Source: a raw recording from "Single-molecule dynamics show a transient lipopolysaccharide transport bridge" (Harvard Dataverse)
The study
The authors label one subunit at a time (LptA, B, C, D or E) of the machine that carries LPS from the inner to the outer membrane, and record single molecules in bacteria, inferred to be live Escherichia coli. Other recordings use induced LptC variants or LpxC inhibition, with controls.

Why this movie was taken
It is one of many untreated recordings made for tracking the labelled subunits. TIRF lights only the cell side next to the coverslip. Yellow to white: labelled LptC, the inner-membrane-anchored subunit (tag and dye unknown). Blue: cell bodies from one inverted phase-contrast still taken about 176 s earlier and repeated in every frame; it cannot show change and may be offset. No stimulus is recorded. 150 frames, 0.10 s apart, 0 to 15.2 s, the start of a 61 s recording. Spot-rich 30.7 µm square crop, 0.080 µm per pixel, smoothed, static background subtracted, fixed contrast with saturation; no bleach or drift correction. Spots may vanish by bleaching, blinking or leaving the lit zone; some may be dye on the glass.

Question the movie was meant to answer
Where are the labelled LptC spots relative to the cells, does each move or stay in place, and how long does it remain visible?

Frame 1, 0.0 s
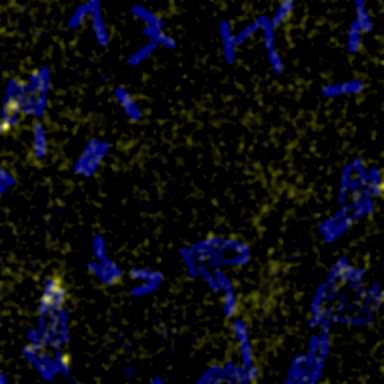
LptC is the link in the LPS export line that sits on the inner membrane. In E. coli, other work shows that LptB uses ATP to drive LptF and LptG, which pull LPS out of the inner membrane. LptC, whose single transmembrane helix sits between those of LptF and LptG (PMC9972910), receives it on its periplasmic domain and passes it to LptA, which bridges the periplasm to LptD and LptE in the outer membrane. The mobility of LptC may therefore report its assembly state. Outside a bridge it should diffuse in the fluid inner membrane, alone or with LptB2FG, whereas within one it is tied to the outer membrane, where proteins barely move. Tracking untreated cells probes that difference.

At this first instant, detectable LptC is sparse and uneven. The brightest spots lie on or beside two clusters of rods, with two at one end of the upper-left group and several at the top and one low on the flank of the lower-left group; a comparably bright one lies at the outer edge of the right-hand cluster. Most other cells show nothing clearly above the mottled background that also fills cell-free glass, probably because few molecules are labelled or lit, not because those cells lack LptC. Some bright patches may hold several molecules. Spots at cell edges cannot be firmly assigned, given the earlier, possibly offset cell image, and one frame cannot separate bridged from free LptC.

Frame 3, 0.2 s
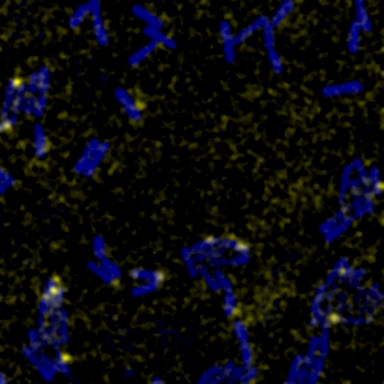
Some labelled LptC is already behaving as if held in place. The flank spot of the lower-left cluster dims at 0.1 s, then brightens again within about 0.15 µm of where it began. The spot at the outer edge of the right-hand cluster also seems steady, but the edge of the view cuts through it, so its sideways motion cannot be judged. In other work, single-helix proteins diffuse in this membrane at about 0.05–0.4 µm²/s (PMC4276291); at 0.1–0.3 µm²/s, free LptC would usually wander 0.3–0.5 µm in this time. Tethering through an LptA bridge would fit, but so would slow diffusion, chance or dye on glass; two steps cannot decide.

In the upper-left cluster, one spot fades while another strengthens nearly 2 µm away. Both are visible at 0.1 s, so these are probably two molecules rather than one that travelled. Spots also emerge on the central and lower-right clusters, the latter already faintly visible. Blinking or movement into the lit zone probably reveals them, since new LptC synthesis would be too slow.

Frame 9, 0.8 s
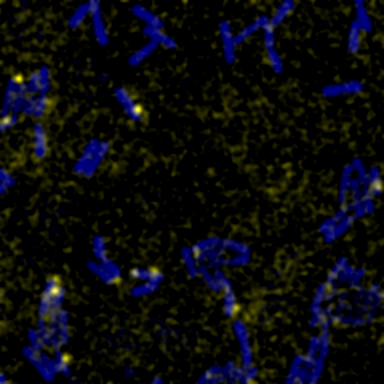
Labelled LptC now separates more clearly into spots that hold position and spots that move or vanish. The flank spot of the lower-left cluster stays within about 0.1 µm over 0.6 s, and the upper-left top spot within roughly 0.3 µm. At the free diffusion rates assumed earlier, 0.5–0.8 µm would be typical. This strengthens the case for confinement, probably by an LptA bridge for at least some, though dye on glass remains possible. The right-hand edge spot stays cut off by the edge of the view until 0.7 s, so it adds nothing.

By contrast, the spot at the bend of the small V-shaped cell pair shifts about 0.5–0.6 µm in small successive steps, as slowly diffusing, unbridged LptC could, if it is one molecule throughout. On the single tilted rod, LptC lights up beside one pole and becomes one of the brightest spots, wandering up to about 0.5 µm around that pole.

On the central cluster, both upper-edge spots are lost by 0.4 s, and another appears at its left end by 0.7 s. The lower-right cluster's spots also fade. Bleaching, blinking or movement out of the lit zone could end these sightings, so their brief visibility does not measure bridge lifetime.

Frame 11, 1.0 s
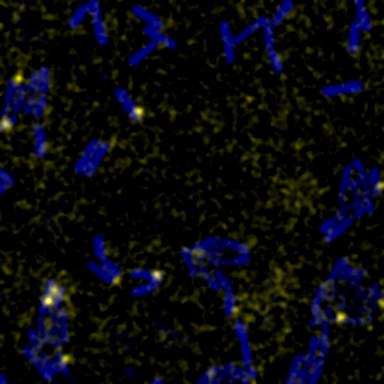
Labelled LptC keeps showing two behaviours. The flank spot of the lower-left cluster and the top spot of the upper-left cluster again shift by less than 0.1 µm, the steadiness expected if bridges anchor LptC, although dye on glass would look the same. The spot at the bend of the V-shaped pair moves a further 0.3 µm or so, consistent with slow diffusion. The right-hand edge spot, now fully in view, shifts by less than 0.2 µm and stays bright, too briefly to classify.

LptC also brightens elsewhere. In the lower-right cluster the faded signal strengthens again from 0.9 s, about 0.3 µm from its earlier place, then shifts by a similar distance, so it is probably mobile if it is one molecule. At the top of the lower-left cluster, a spot strengthens about 1 µm below the topmost one, which fades. Both are visible at 0.9 s, so they are separate molecules that blink, bleach or cross the lit zone. The spot at the tip of the V also vanishes, which does not show that a bridge came apart.

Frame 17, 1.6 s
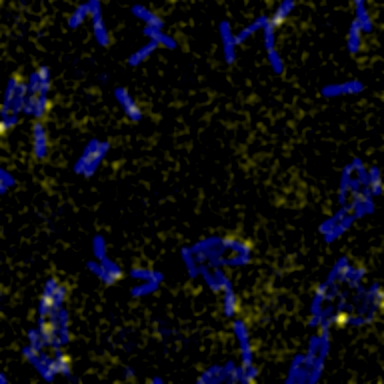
Labelled LptC in the lower-right cluster now holds its place: the bright spot stays visible throughout and wanders only about 0.2 µm in 0.6 s. My earlier inference that it was mobile therefore no longer describes its current state. It could be a molecule that diffused and was then captured into a bridge, or a second, already tethered molecule that became visible nearby. The lower-left flank spot again shifts by less than 0.1 µm, as anchored LptC should, although dye on glass is still not excluded for either.

On the V-shaped pair, LptC instead moves about 0.8 µm back from the bend along one arm by 1.4 s, then vanishes by 1.6 s. This reversal suggests random diffusion in the inner membrane rather than directed travel, if it is one molecule. The single rod's spot also shifts inward from the tip by roughly 0.3 µm while dimming. Neither loss of signal reveals disassembly, since bleaching, blinking or leaving the lit zone would look the same.

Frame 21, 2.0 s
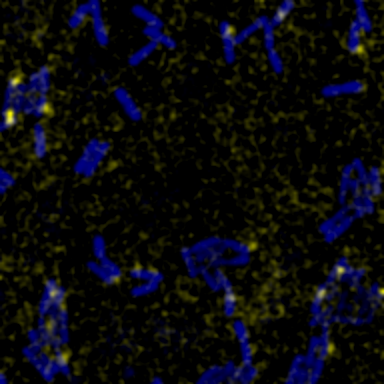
The long-held LptC in the lower-right cluster drops out of detection almost in place: its spot falls sharply at 1.7 s and is lost by 1.8 s, with no visible track leading away. That favours bleaching or blinking, though release from a bridge into motion too fast to resolve in one exposure would also fit. A second LptC spot strengthens nearly 4 µm away at the top of the cluster before the first is lost, so it is a different molecule. It then stays within about 0.15 µm from 1.8 s, as a bridged molecule would.

In the lower-left cluster, LptC shows both behaviours on neighbouring cells or parts of one cell. The mid-cluster spot holds its place until it fades at 2.0 s, while the upper spot shifts roughly 0.7 µm toward the top, probably by diffusion. The flank spot dims but hardly moves.

The upper-left cluster's lower spot disappears at 1.8 s. The signal that brightens about 1 µm inward at 2.0 s is a close pair about 0.5–0.6 µm apart, probably two molecules, and neither can be securely linked to it.

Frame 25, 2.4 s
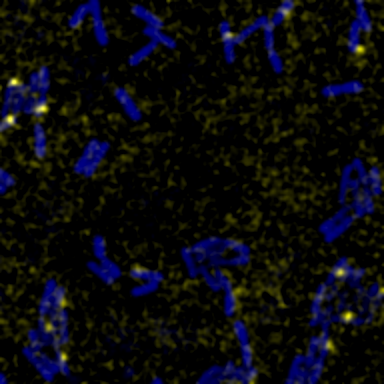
LptC that appeared to be lost can become visible again at the same site. The mid-cluster molecule of the lower-left cluster, which I treated as fading at 2.0 s, recovers by 2.1 s, dims again, and is sharp at 2.4 s, all within about 0.1 µm. The top spot of the lower-right cluster likewise dims around 2.2 s and recovers within about 0.2 µm. Fluctuating dye emission from a held LptC explains this better than a bridge breaking and reforming. The top spot of the upper-left cluster also stays put, as bridged LptC would, though dye on glass is still possible. The lower-left flank spot is looser, straying about 0.2–0.3 µm around 2.3 s, so a little slack or slow motion is possible there.

In the lower-right cluster, the left-side spot fades from 2.2 s, while another emerges at 2.3 s and brightens by 2.4 s. They are nearly 3 µm apart, too far for likely diffusion in that time, so the newcomer is probably a separate molecule. Of the close pair low in the upper-left cluster, the upper member fades after 2.1 s while the lower one stays bright within about 0.1 µm, which favours two molecules, the lower one held.

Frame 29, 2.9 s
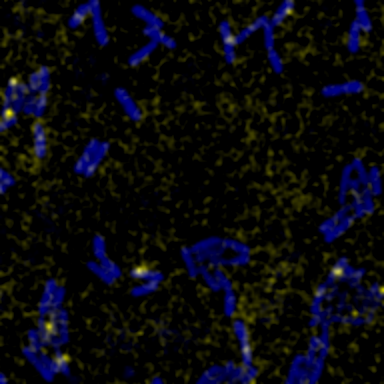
Some LptC remains held in place even as other labelled molecules drop out. The top spots of the upper-left and lower-right clusters and the mid-cluster spot of the lower-left cluster each stay within about 0.2 µm, as bridged LptC would, though dye on glass would also fit. The lower-left flank spot dims but is still there at 2.9 s, back at the site where it was first seen. LptC at the tip of the V-shaped pair's upper arm brightens nearly in place, more like changing emission or illumination than arrival.

At the tip of the upper-right cell chain, a spot stays near one site until 2.8 s and is gone by 2.9 s. Such abrupt loss favours bleaching or blinking, although it broadens just beforehand, so release into fast motion cannot be excluded.

In the upper-left cluster, the lower outer spot dims at 2.5 s while a second becomes visible about 0.7–0.8 µm nearer the top spot and takes over by 2.6 s, then drifts partly back. Both show at 2.5 s, so two molecules exchanging visibility are likelier than one that moved. The lower-right cluster's lower spot shifts roughly 0.6 µm while fading, consistent with mobile LptC.

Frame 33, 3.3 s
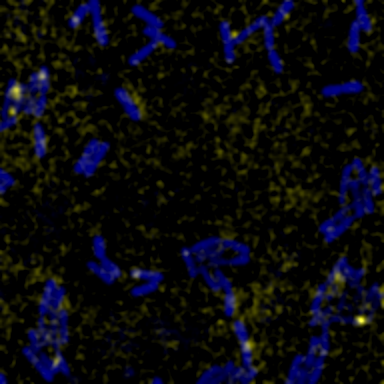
LptC in the upper-left cluster now shows that a long-held position need not be permanent. Its top spot smears at 3.0 s, then is bright again about 0.7-0.8 µm farther down by 3.1 s, where it stays before broadening at 3.3 s. If this is one molecule, it was released, moved and was briefly held again, so my earlier reading of that spot as anchored, or as dye on glass, is weaker; a neighbour lighting up as the first fades is equally possible. The spot below it shifts only about 0.3 µm and dims.

In the lower-right cluster, the dim lower spot drifts roughly 0.7 µm by 3.2 s, then turns bright and sharp and stays put. A mobile molecule blurs during exposure, so capture, perhaps into a bridge, would fit, but so would a separate molecule, and two frames are too few to tell.

The mid-cluster LptC of the lower-left cluster holds position until 3.2 s and is undetectable at 3.3 s. Given its earlier recovery, another dark spell or bleaching is likelier than disassembly.

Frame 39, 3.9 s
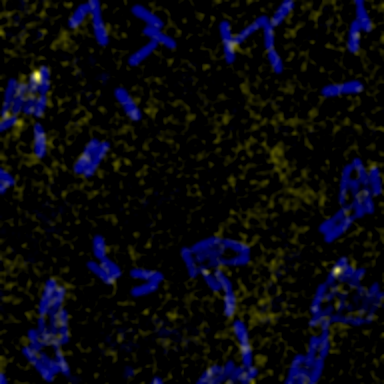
LptC on the left rod of the H-shaped chain shows slow travel in a single line of sightings. Visible since about 2.3 s, it moves roughly 0.6 µm along the rod between 3.4 and 3.9 s, in steps typically 0.2 µm long, as unbridged LptC diffusing in the inner membrane would.

In the lower-right cluster, a brief pause proves weak evidence of capture. The lower spot that had sharpened and stopped by 3.3 s wanders back about 0.9 µm by 3.7 s, dimming and rebrightening on the way, and is lost at 3.8 s. If it is one molecule, this suits slow diffusion or short-lived binding better than the capture I suggested. At the top of the same cluster, LptC shifts roughly 0.3 µm by 3.4 s, dims, then stays within about 0.2 µm through 3.9 s, as a bridged molecule would.

In the upper-left cluster, the long-held spot broadens and is lost at 3.6 s, flickering only faintly after that, while LptC on the neighbouring rod brightens and shifts only about 0.3 µm. Both were already visible at 3.3 s, so these are separate molecules.

LptC on the V-shaped pair's tip holds its site until it vanishes at 3.7 s, favouring bleaching or blinking. Right-hand edge LptC is seen for only about 0.3 s, too briefly to classify.

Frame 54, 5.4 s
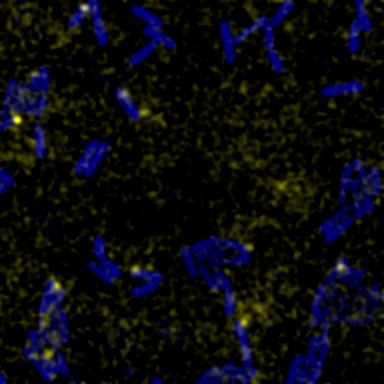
Labelled LptC on the H-shaped chain changes from moving to held. The molecule that had been creeping along the left rod stops near the junction at 4.0 s and stays within about 0.1 µm until 5.1 s, where free diffusion at the rates assumed earlier would usually carry it 0.7–1.2 µm. It then shifts about 0.5 µm farther and is gone by 5.4 s. Capture into an LptA bridge followed by release would fit, as would brief trapping in the membrane or successive molecules; dye on glass would not have travelled there.

In the upper-left cluster, outer-edge LptC also holds its site from about 4.1 to 5.1 s. A second spot lights up about 1 µm away while the first is still visible, so only the second remaining at 5.4 s means one molecule was lost, not that it jumped.

Mobile LptC is seen elsewhere. In the lower-left cluster, one spot runs about 1.2 µm toward the top between 4.3 and 5.0 s in small steps, and on the V-shaped pair LptC creeps about 0.8 µm along the upper arm toward its tip between 4.4 and 5.4 s. Both are probably unbridged and diffusing if each is one molecule.

LptC atop the lower-right cluster is mostly undetectable, then returns within about 0.4 µm, which could be a blink or a second molecule.

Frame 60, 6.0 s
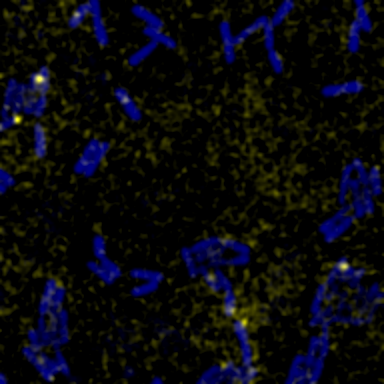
Labelled LptC still falls into held and wandering groups. The lower outer spot of the upper-left cluster stays within about 0.1 µm. The spots at the gap in the cell chain below the central cluster and atop the lower-right cluster stay within roughly 0.2 µm, the last dimming near 5.6 s and recovering in place. That suits LptC tied to the outer membrane through an LptA bridge, though dye on glass could explain the chain-gap spot.

Just above that gap, LptC drifts about 0.5–0.8 µm along a rod from 5.6 s. The single rod's pole spot shifts inward by roughly 0.5 µm before disappearing at 5.8 s. Both fit slow diffusion in the inner membrane.

On the central cluster, a spot becomes bright on the upper edge at 5.7 s, about 2 µm from one lost after 5.5 s, so they are probably separate molecules. The V-shaped pair's creeping LptC fades by 5.8 s near its last position, favouring bleaching or blinking.

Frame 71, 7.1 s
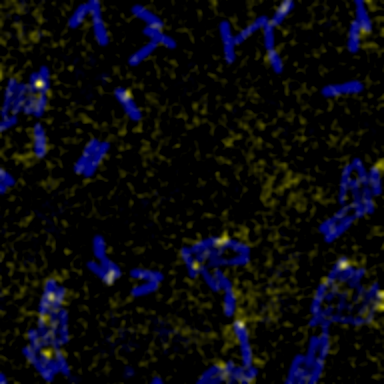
Several labelled LptC molecules drop out and return, again showing that loss of signal is not loss of a bridge. The spot atop the lower-right cluster dims at 6.5 s, is undetectable until 6.9 s, then returns by 7.1 s within about 0.1 µm. Blinking of a held, probably bridged molecule explains this best, though dye on glass also fits. The upper-left cluster's top spot fades by 6.4 s and comes back about 0.4 µm lower, so slow diffusion or a second molecule is equally possible. The chain-gap spot also reappears roughly 0.3 µm away, weakening my earlier case that it was held.

The upper-left cluster's lower outer LptC keeps its place to 6.5 s and is gone by 6.7 s, with no track leading away, which favours bleaching or blinking. On the central cluster, LptC on the upper edge holds within about 0.1 µm from 6.3 to 7.0 s, then shifts about 0.4 µm at 7.1 s, so it was either anchored and let go or joined by a neighbour. On that cluster's lower side, LptC flickers at one site until 6.8 s. In the lower-left cluster, a low spot emerges at 6.7 s and soon stays within about 0.3 µm, too briefly to classify.

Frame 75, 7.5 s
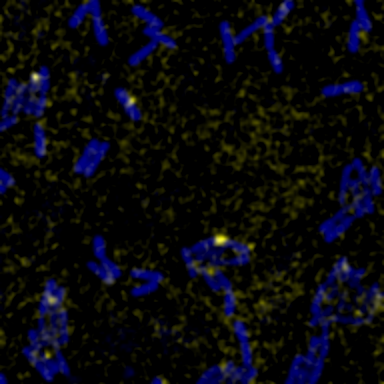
Labelled LptC on the central cluster's upper edge behaves as if anchored again: after its 0.4 µm shift, its spot brightens sharply at 7.2 s and stays within about 0.1 µm through 7.5 s, roughly 0.2 µm from the site it held before. Recapture into an LptA bridge would fit, as would a second, already held molecule lighting up. The lower-left cluster's low spot also dims and returns within roughly 0.1 µm, strengthening the case that it is held.

On the single rod, LptC instead moves about 0.5–0.6 µm inward from the pole in successive steps, probably diffusing unbridged in the inner membrane. The upper-left cluster's top spot shifts a similar distance toward the top, but is undetectable at 7.4 s before it shows there, so its identity is less certain.

At the central cluster's lower side, LptC lights up at 7.2 s within about 0.2 µm of the site it occupied until 6.8 s, which looks like a blinking, held molecule. Another about 1.4 µm away is visible alongside it at 7.3 s, so these are two molecules. Chain-gap LptC fades in place by 7.4 s, favouring bleaching or blinking.

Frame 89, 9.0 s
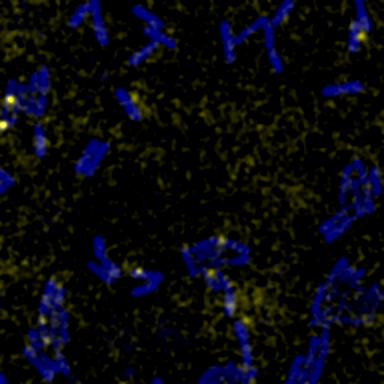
The single rod carries two labelled LptC molecules. One lies toward mid-cell and another lights up at the opposite pole; both shine together at 7.6, 7.8 and 7.9 s, and again at 8.5–8.7 s, up to about 1.6 µm apart. The apparent shift from one end to the other is therefore two molecules exchanging visibility, not one shuttling along the cell. The pole molecule lingers within roughly 0.4 µm for about a second, which slow diffusion, a loose tether or the cell's end confining it could each explain.

The central cluster's lower-side spot holds within about 0.2 µm throughout, and the upper-right chain's for about 1.2 s, as LptC bridged to the outer membrane should, though dye on glass is not excluded. The upper-edge spot keeps within roughly 0.4 µm to 8.5 s, then fades and broadens, so anchoring is less sure.

The upper-left cluster's top spot is lost by 8.0 s. LptC on its outer rod lights up at 8.4 s and holds within about 0.1 µm from 8.5 s; a second bright outer spot shines beside it at 9.0 s, so they are separate molecules.

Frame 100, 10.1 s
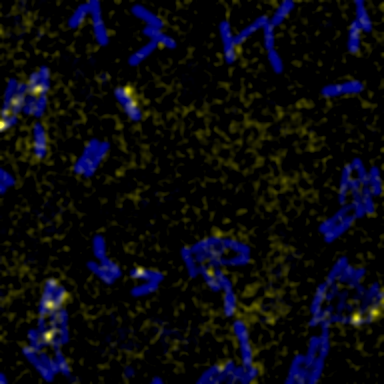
The single rod's two LptC molecules are again resolved: at 9.4 s they shine together about 1.3 µm apart, and two spots are visible again from 9.8 to 10.1 s. Both shift along the cell meanwhile, and the signal stretches at 9.6–9.7 s, as unbridged LptC diffusing during an exposure could, but tracks may be swapping between molecules.

In the upper-left cluster, LptC on the outer rod holds within about 0.2 µm to 9.7 s, vanishes at 9.8 s, and is followed by a broad patch reaching roughly 1 µm lower at 9.9 s. Release into diffusion would fit, as would bleaching or blinking with a neighbour lighting up. The spot emerging on the inner rod at 9.7 s overlaps it in time, so it is another molecule.

LptC at the tip of the V-shaped pair, and on the central cluster's lower side, stays within about 0.2 µm. The latter has now held for roughly 2.9 s without a gap, favouring a bridge, though dye on glass remains possible.

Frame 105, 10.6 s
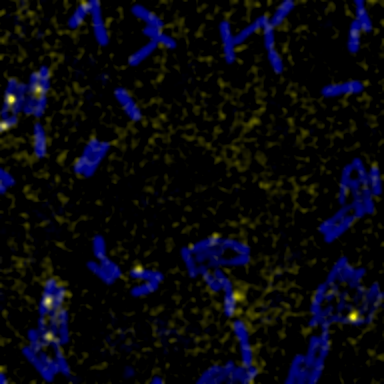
The central cluster's lower-side LptC reaches the end of its long stay: it holds close to its site to 10.3 s, making about 3.1 s in all, then is undetectable from 10.4 s. Loss in place, with no visible track leading away, favours bleaching or blinking, so 3.1 s is only a minimum for any bridge. LptC beside the chain below shows at 10.3 s, before that loss, so it is a different molecule.

The upper-left cluster's outer-rod LptC sharpens from a broad patch while shifting about 0.4 µm, then stays within roughly 0.15 µm from 10.4 s. It settles within about 0.15 µm of the site held until 9.7 s. That suits a tethered molecule coming back from a dark spell, with a mobile neighbour supplying the patch between, though one molecule leaving and being recaptured nearby would look similar. The lower-right cluster loses one of its two spots; the other flickers within about 0.5 µm. The lower-left mid-cluster spot holds more tightly.

On the single rod, the pole LptC disappears by 10.2 s, and the other brightens off mid-cell at 10.4–10.5 s before vanishing, too briefly to classify.

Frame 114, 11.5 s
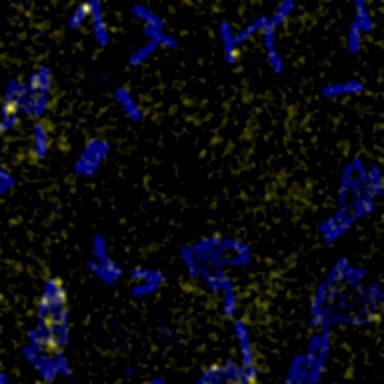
Labelled LptC in the upper-left cluster changes from held to moving. The outer-rod molecule stays within about 0.1 µm until 11.3 s, then slides roughly 0.7 µm down the rod by 11.5 s, passing an intermediate position at 11.4 s as one bright spot. That favours real movement over one molecule fading as a neighbour lights up. The inner-rod spot is equally steady, then shifts about 0.5 µm the opposite way while dimming, so sample drift cannot explain both. Release from a bridge or from brief confinement into membrane diffusion would fit. Dye on glass becomes unlikely for the outer one.

The lower-left mid-cluster LptC, which I called tightly held, also creeps about 0.6 µm.

Elsewhere, LptC on the lower-right cluster is lost by 10.8 s. On the V-shaped pair it shifts about 0.4 µm back along the arm as it fades, so loosening before bleaching or blinking is possible. LptC beside the H-shaped chain appears at 11.0 s, then shifts roughly 0.4 µm while brightening, too briefly to classify.

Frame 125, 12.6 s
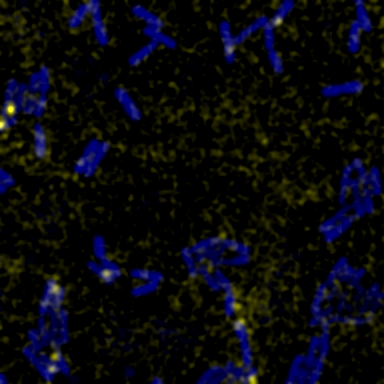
Labelled LptC in the upper-left cluster stops after its slide: the outer-rod molecule stays within about 0.15 µm from 11.5 to 12.6 s. Hold, move, hold would fit LptC leaving one bridge and joining another, but also brief trapping in the membrane. Its spot becomes about half again as bright from 11.8 to 12.3 s, then returns to its former level without moving, probably because a second labelled molecule overlaps it for half a second. Its inner-rod neighbour instead wanders about 0.7 µm and is lost by 12.6 s. The spot lower on the outer edge, glimpsed at 11.9 s and bright from 12.3 s, is a separate molecule, since both shine together.

In the lower-right cluster, LptC brightens at one place on the lower edge at 11.9 s and at another roughly 1 µm away at 12.0 s. Signal remains at both places at 12.0 and 12.1 s, so two molecules are likelier than one that travelled.

LptC also becomes visible on both sides of the chain gap, about 1.6 µm apart at 12.4 s. These two molecules each shift about 0.3 µm by 12.6 s, too briefly to classify. The lower-left mid-cluster LptC is lost by 11.8 s, without showing whether it was released.

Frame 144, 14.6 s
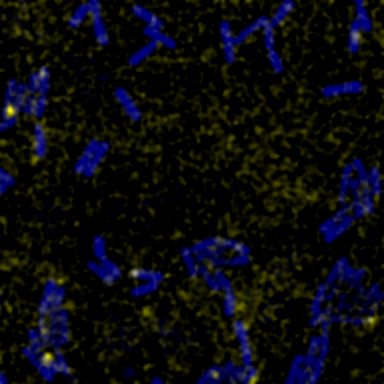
Labelled LptC in the upper-left cluster is now behaving as anchored: after its slide, the outer-rod molecule stays within about 0.15 µm to 14.6 s, roughly 3 s in all. Membrane diffusion even at the slow end of rates measured in other work, 0.05 µm²/s (PMC4276291), would hardly ever leave it so still. This weakens brief trapping as an explanation and favours LptC having joined a bridge, although another immobile partner would look the same. The molecule lower on that edge is lost by 13.0 s.

LptC also holds on other cells. On the single tilted rod beside this cluster, it is bright from 13.1 s, drifts about 0.4 µm inward, stays within roughly 0.1 µm from 13.6 s, then dims and vanishes by 14.4 s. Release into fast motion or bleaching would both fit. On the upper-right chain, it holds within roughly 0.3 µm for 1.3 s.

In the lower-left cluster, the upper of two neighbouring spots stays put from 13.1 to about 14.0 s. The lower signals, well over 1 µm apart, shine together at 13.2–13.5 s, so they are separate blinking molecules rather than one that moves between sites. LptC at the chain gap fades near its site by 14.0 s, so its loss says little about disassembly.

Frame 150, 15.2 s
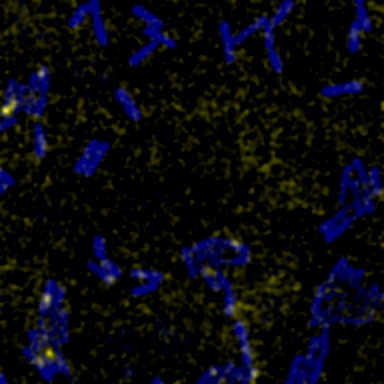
Anchored-looking LptC in the upper-left cluster becomes less certain. The outer-rod molecule dims at 14.7 s and its signal now lies about 0.3 µm from the long-held site. It is barely detectable at 14.9 and 15.1 s, then is bright at 15.2 s in the shifted place. The spot is also stretched along the rod then, with a second peak about 0.8 µm away, so an overlapping neighbour is likely and renewed motion possible. Blinking of a bridged molecule alone would not move the signal.

In the lower-left cluster, the low LptC shifts about 0.4 µm by 14.9 s, then stays within 0.1 µm, suggesting slow motion followed by a pause. On the bent cells left of the V-shaped pair, LptC brightens, holds within roughly 0.3 µm from 14.8 to 15.1 s, then fades nearly in place, favouring bleaching or blinking.

The central cluster's upper edge carries two separate molecules, visible together at 14.8 s. One vanishes at 14.9 s, returns about 0.3 µm away and is lost by 15.2 s, so visibility still gives only a minimum for any bridge's lifetime.

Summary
LPS export needs a physical link across the periplasm. Other work shows that LptB2FG uses ATP to extract LPS, which passes through LptC to LptA and on to LptDE. Free LptC should diffuse in the inner membrane; bridged LptC should be tied to the nearly immobile outer membrane. Other E. coli work supports this logic: a link across the envelope gave the inner-membrane protein TolA the low mobility of outer-membrane proteins (PMC5852019).

In these untreated cells, labelled LptC stayed sparse and uneven, and showed both behaviours without an overall trend. Some spots held position: the lower-left flank spot from 0.0 to 2.9 s and the central cluster's lower-side spot for about 3.1 s until 10.3 s. Others wandered, as in the lower-left cluster (4.3–5.0 s) and along the V-shaped pair's arm (4.4–5.4 s). Some apparently switched: LptC on the H-shaped chain crept along a rod, held near the junction from 4.0 to 5.1 s, then shifted and vanished; in the upper-left cluster, one held, slid about 0.7 µm at 11.3–11.5 s, then held again for about 3 s. LptC often faded and returned near the same site, so emission probably fluctuates without the bridge changing.

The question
The movie answers this partly. About 97% of clear spots lie within 0.4 µm of a cell, against 24% of the area, so dye on glass explains few of them; edges, poles and the possibly offset cell image still prevent firm assignment to a cell or membrane. LptC shows held, slowly moving and switching behaviour: compare 7.2–10.3 s on the central cluster with 4.4–5.4 s on the V-shaped pair and 11.2–14.6 s in the upper-left cluster. Spots last from one or two frames to about 3 s, occasionally longer if gaps or possible changes of molecule are bridged. These are visibility times, not bridge lifetimes. No LptC on the cells stays at one spot throughout, whereas an LptD recording has still spots lasting all 15 s, many on bare glass. Fast molecules may blur away and neighbours can exchange visibility, so the fractions held and free cannot be read here.

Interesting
1. LptC may switch between held and mobile states. The upper-left hold–slide–hold, with a neighbour moving the opposite way, and the H-chain arrival could mean bridges release and recapture LptC within seconds. Confidence is low to moderate: the slide passes through an intermediate position, but molecules do overlap and exchange visibility, as on the single rod. Sparser labelling, faster exposures and an LptC variant unable to bind LptA would test it.

2. LptC signal recurs at some sites, such as low in the lower-left cluster (5.4 and 15.2 s) and the central cluster's lower side (6.0–6.8 and 7.2–10.3 s). This could reflect lasting bridge sites, cell ends confining diffusion, or repeated blinking. Confidence is low. Two-colour imaging with LptD, and comparison with randomised positions over the full 61 s, would help.

3. LptC detection differs between cells: the upper-left and lower-left clusters repeatedly show spots, whereas several rods show almost none. Expression or labelling could vary, but so could contact with the lit zone. The pattern is fairly clear, its cause unknown. Total LptC signal per cell in epifluorescence, plus an even membrane marker in TIRF, would separate these.

